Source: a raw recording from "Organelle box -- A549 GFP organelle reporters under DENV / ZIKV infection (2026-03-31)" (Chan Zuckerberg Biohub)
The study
Live human A549 lung adenocarcinoma cells, each well carrying one GFP-tagged organelle marker, were imaged in 3D every 6 hours on a spinning-disk confocal, uninfected or infected with Dengue or Zika virus. The collection allows organelles and cell shape to be compared between conditions over time.

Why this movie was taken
It is one of 9 Zika fields (well D3) with the EEA1 marker; Dengue (C3) and uninfected (A3, B3) fields share its layout and fixed contrast. It was not chosen for what it shows and may be uneventful. Left panel: GFP-tagged EEA1, a marker for early endosomes, as a maximum projection that may not span the whole cell depth (gamma 0.7; brightest parts can saturate). Right panel: label-free phase, one plane. Scale 0.352 µm per pixel. There are only 4 frames, at 0, 6, 12 and 18 h after the first; filming began a few hours after virus was added, exact delay and dose not given. No channel shows which cells are infected. Cells can move, divide or detach unseen between frames, and bleaching, drift and focus are uncorrected.

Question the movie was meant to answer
In a Zika-infected well, do the EEA1 signal and the cells' appearance in phase change over 18 h, and if so how?

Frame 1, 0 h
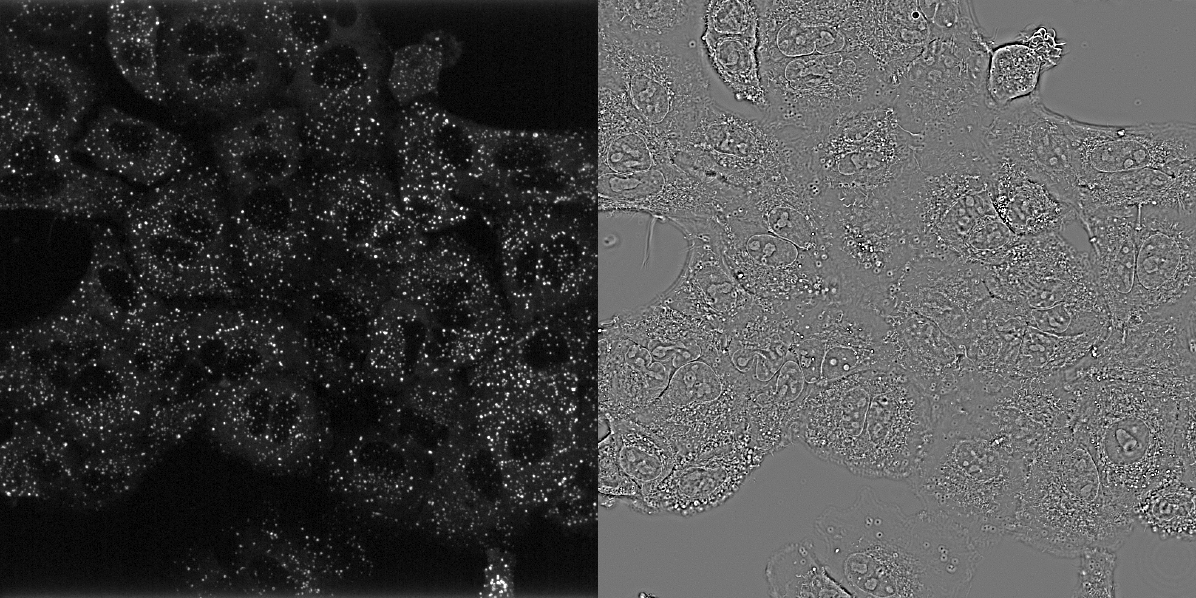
These A549 cells are sorting internalised cargo through many small, dispersed early endosomes. EEA1 is recruited from the cytosol to early endosomes by active Rab5 and the lipid PI3P, and tethers incoming vesicles so they can fuse; cargo is then recycled or sent on toward lysosomes. Here GFP-EEA1 marks discrete puncta throughout the cytoplasm over a faint haze, probably the unbound cytosolic pool. Nuclei stand out as dark ovals, and the few puncta over them probably lie above or below in the projection. Marker brightness and puncta density differ between neighbours, most simply through unequal expression.

In other work, Zika enters by clathrin-mediated endocytosis, fuses from acidifying endosomes and replicates on ER membranes. Since virus was added hours earlier, much of the first entry has probably already occurred, so the movie mainly tests whether later infection redistributes endosomes or damages cells.

For now, most cells look healthy: they form a flat, spread epithelial sheet with open gaps, smooth nuclear outlines, clear nucleoli and granular cytoplasm. One cell beside a gap is contracted, with a blebbed-looking cluster attached, suggesting stress or death, but a single cell cannot be attributed to virus. No endosomal clustering or swelling common to the sheet is evident, and infected cells cannot be identified.

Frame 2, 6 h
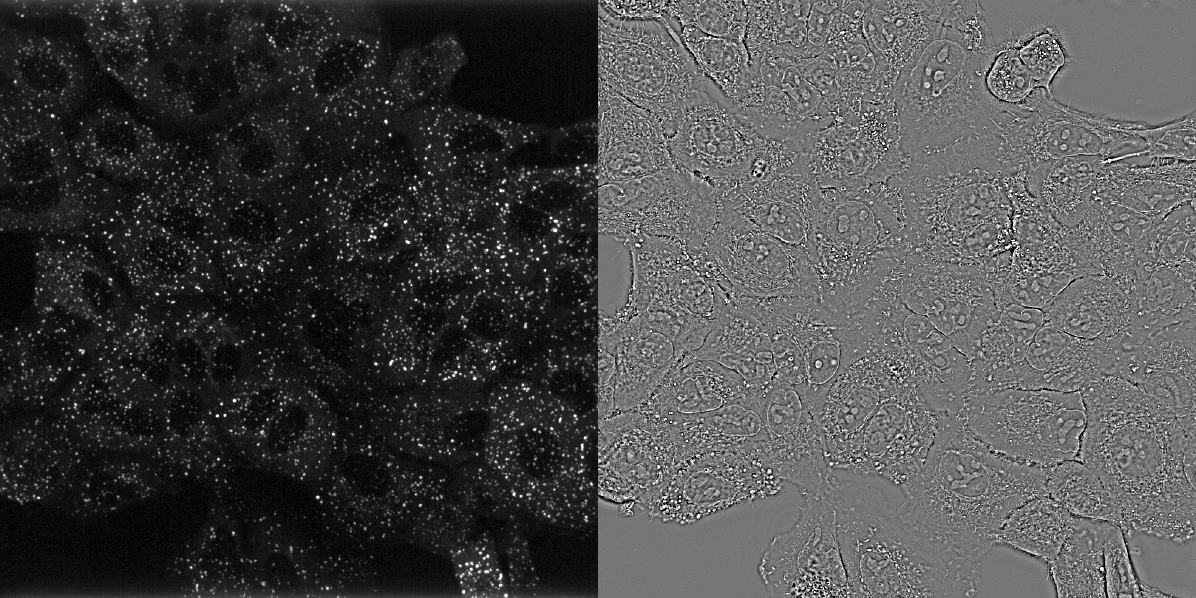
The sheet is still rearranging and its early endosomes remain dispersed, so these six hours give no clear sign of a sheet-wide viral effect. Cells have spread into the free space, and open substrate falls from about 15% to 9% of the field: the gap at the left margin has shrunk to about a quarter of its visible area, the EEA1-poor cleft among the right-hand cells has filled, and cells below now reach the main sheet. Crawling and spreading probably explain this, with growth possibly contributing.

EEA1 still marks hundreds of separate puncta around dark nuclei, at nearly the same density as before, so Rab5- and PI3P-dependent recruitment is probably intact. Cells on the right still hold brighter, larger puncta than those on the left, including one very bright cell at the lower edge, but both were already so at 0 h. This is a persistent difference between cells, most simply unequal expression, and not a new clustering response.

Nuclei and nucleoli still look normal. The contracted cell by the upper gap has not detached; in its place are two compact bodies pressed together, the second where the ragged cluster was. Both carry EEA1 puncta and haze, so they could be two living cells, possibly sisters from a recent division, and my suggestion of death is less secure.

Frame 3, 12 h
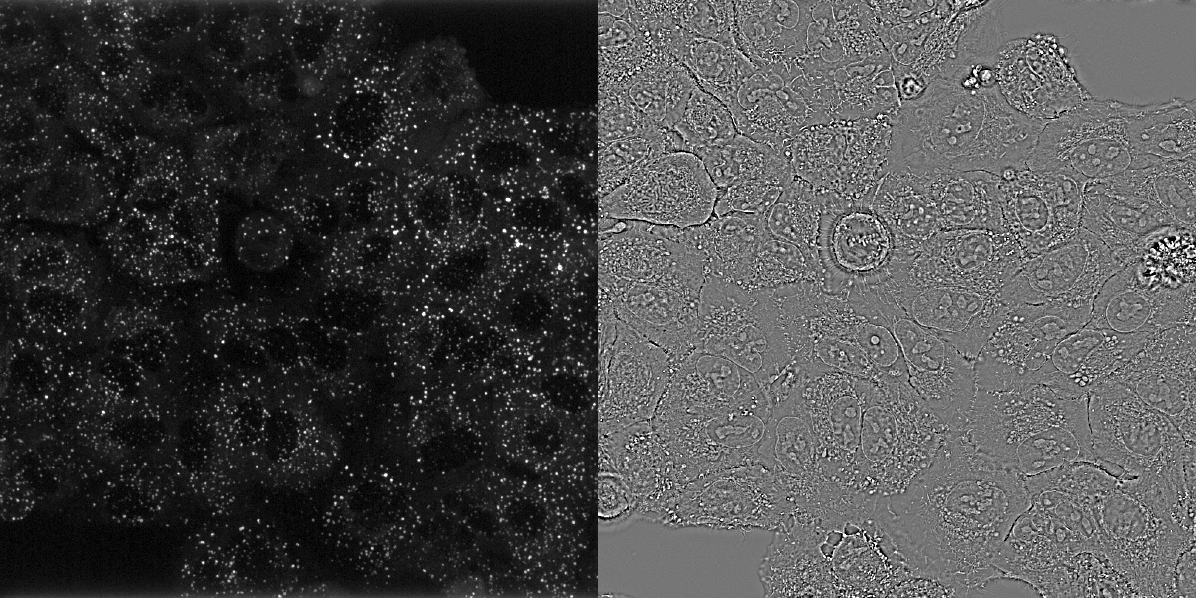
The sheet is still growing and closing its gaps: the left-margin gap has filled within this field and the cells below have merged with the main sheet. One central cell is in mitosis. It has rounded to about 20 µm across on fine retraction fibres, and a dense bar crosses its middle, as expected for chromosomes aligned at metaphase. Its EEA1 haze shows no sharply dark nucleus, which fits nuclear envelope breakdown. Early endosomes persist in it at about the sheet's usual density, mostly toward the cell edge; in other cells, Rab5 vesicles gather near spindle poles and move along the spindle (PMC6163544), which is not evident here. Near the left margin a raised cell has a thread-like nuclear texture without clear nucleoli and could be entering mitosis, though this is less certain.

By the upper gap, the two compact bodies have given way to a broader, granular, attached mass. Its puncta are as dense as its neighbours' but dimmer, over a brighter haze. If this is the same material, it respread, so my early suggestion of death now looks unlikely. A newly visible, coarsely blebbed body at the right is a better candidate for a dying cell, but one is no evidence of a viral effect.

Elsewhere EEA1 endosomes stay dispersed. One cell below the upper gap has bright puncta ringing its nucleus. The very bright cell at the lower edge is gone, probably moved out of view, and there is no progressive, sheet-wide clustering.

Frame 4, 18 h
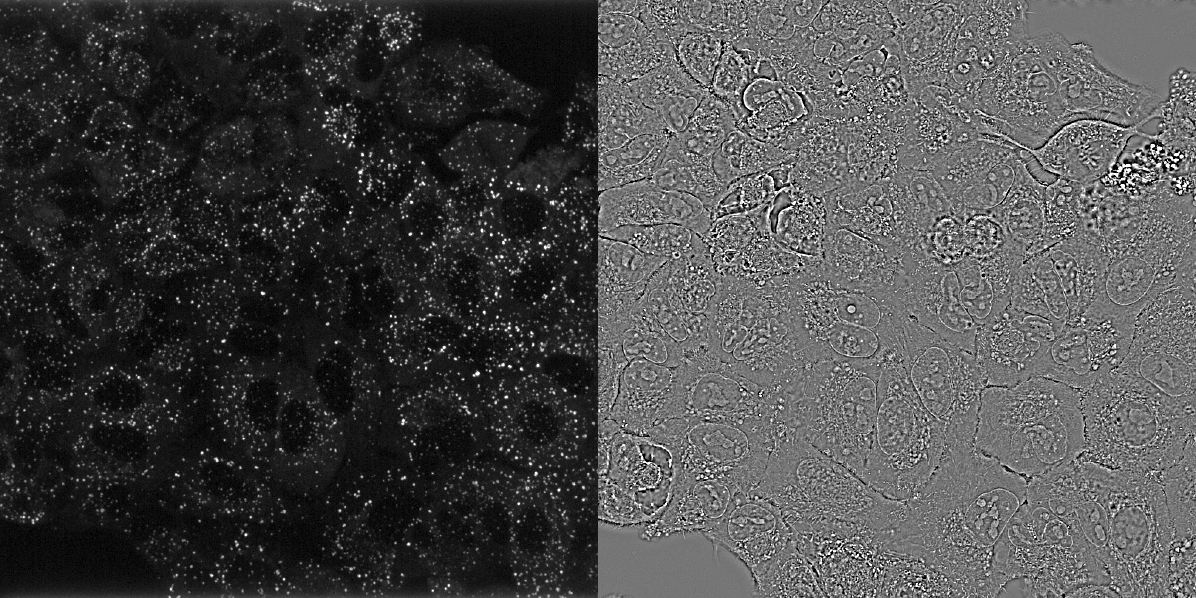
The sheet keeps most of its early endosomes dispersed to the end, while cells by the upper gap show both death and probable division. Next to that gap, a granular, disrupted mass carries diffuse EEA1 haze with almost no puncta, as expected if a dying cell has lost endosomal organisation. It may be the blebbed body seen lower down at 12 h, but that link is uncertain. Beside it, a cell has drawn in between tapered processes and retraction fibres. Within it, short rod-like bodies form a rosette with no nuclear outline, and EEA1 haze is only slightly weaker there, whereas intact nuclei are clearly dark. It is therefore probably entering mitosis, at about prometaphase, and mitotic rounding would explain the cleft around it better than damage from its neighbour. Its endosomes remain as separate puncta.

The granular mass at the gap has spread into a flat region with two adjacent nuclei, so it is probably two viable cells or one binucleate cell.

The metaphase cell is gone and flat cells occupy its place. Division would fit, but no daughters can be traced; two touching rounded bodies lie nearly 40 µm away, lack matching EEA1, and could be other rounded cells or dying material.

Some cells hold compact juxtanuclear patches of puncta, one where a perinuclear ring lay at 12 h, possibly from inward transport or crowding. Over 18 h, this field shows continued proliferation and local death but no sheet-wide EEA1 change, and neither can be assigned to Zika without infection labels.

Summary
These A549 cells sort internalised cargo through early endosomes, to which active Rab5 and PI3P recruit EEA1 so that incoming vesicles can tether and fuse. Throughout the movie, GFP-EEA1 marks many separate puncta around dark nuclei, so endosomal recruitment probably persists in most cells.

At 0 h the cells form a flat sheet with open gaps. They spread and proliferate into the free space, so that open substrate falls from about 15% of the field at 0 h to 9%, 6% and 5%; by 12 h the left-margin gap has closed and the lower cells have joined the sheet. At 12 h a central cell is in metaphase, with an aligned chromosome bar, retraction fibres and no sharply dark nucleus, yet it keeps early endosomes. At 18 h a drawn-in cell by the upper gap is probably in prometaphase. Beside that gap, a contracted cell at 0 h is replaced by two compact bodies at 6 h and a spreading granular region at 12–18 h that finally shows two nuclei, possibly the same material recovering or dividing.

A coarsely blebbed body appears at 12 h. By 18 h a disrupted mass with hazy EEA1 and almost no puncta lies near the gap, suggesting local death.

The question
The movie answers this partly. EEA1 endosomes stay numerous and dispersed in all four frames, at about 7 detected puncta per 100 µm² of cell area throughout. Brighter puncta on the right are present from 0 h; a perinuclear ring at 12 h and compact clusters at 18 h affect only some cells. Puncta in the left half are slightly dimmer at 12–18 h (about 7%), which bleaching, focus and changing cell positions could explain.

In phase, the sheet becomes more continuous, while mitotic rounding (12 and 18 h) and local death (12–18 h) appear. Most nuclei and borders remain intact at 18 h. Three uninfected fields also keep dispersed EEA1 puncta and close their gaps, and they too contain rounded or dividing cells and blebbed masses, so none of these features is specific to the Zika well. A subtle effect could still be missed, because infected cells are unmarked and there is no pre-infection frame. In another study of A549 cells, at one infectious unit per cell, rounding and weakening of the layer began about 24 h after Zika was added and detachment was complete near 60 h (PMC9431523), so this movie may end before most damage.

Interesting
1. Several cells at 18 h, in the upper left and at the left margin, contain or border large, smooth, curved profiles. At the left margin they form crescents around a rounded granular body, which would fit one cell inside another, as in entosis (PMC7563411); vacuoles or retracting edges remain possible. Similar profiles cap a nucleus near the lower edge at 12 h, and a smooth-edged space lies at the left margin at 0 h, so they need not be a late effect. Zika induces ER-derived vacuoles in some other cells (PMC9555206), but my confidence in that here is low. Membrane and ER markers, viral-antigen staining and more uninfected fields would separate these possibilities.

2. The granular region by the upper gap spreads while its EEA1 puncta, as dense as elsewhere, stay dimmer than average over a brighter haze. A smaller membrane-bound share of EEA1, from reduced PI3P or Rab5 activity, could do this, as could greater cell thickness or endosomes outside the projection. The dimmer puncta are fairly clear; their cause is not. A PI3P probe, endogenous EEA1 staining and a transferrin-uptake assay would test this.

3. A central nucleus, possibly the same one throughout, holds two smooth round bodies of similar size at 0 h, a larger and a smaller one at 6 h, and one dominant body with only small companions at 12 and 18 h. Nucleolar fusion or growth of one body would fit, as would a nuclear inclusion. Identity is moderately uncertain; frequent imaging with fibrillarin, nuclear-envelope and DNA markers would resolve it.

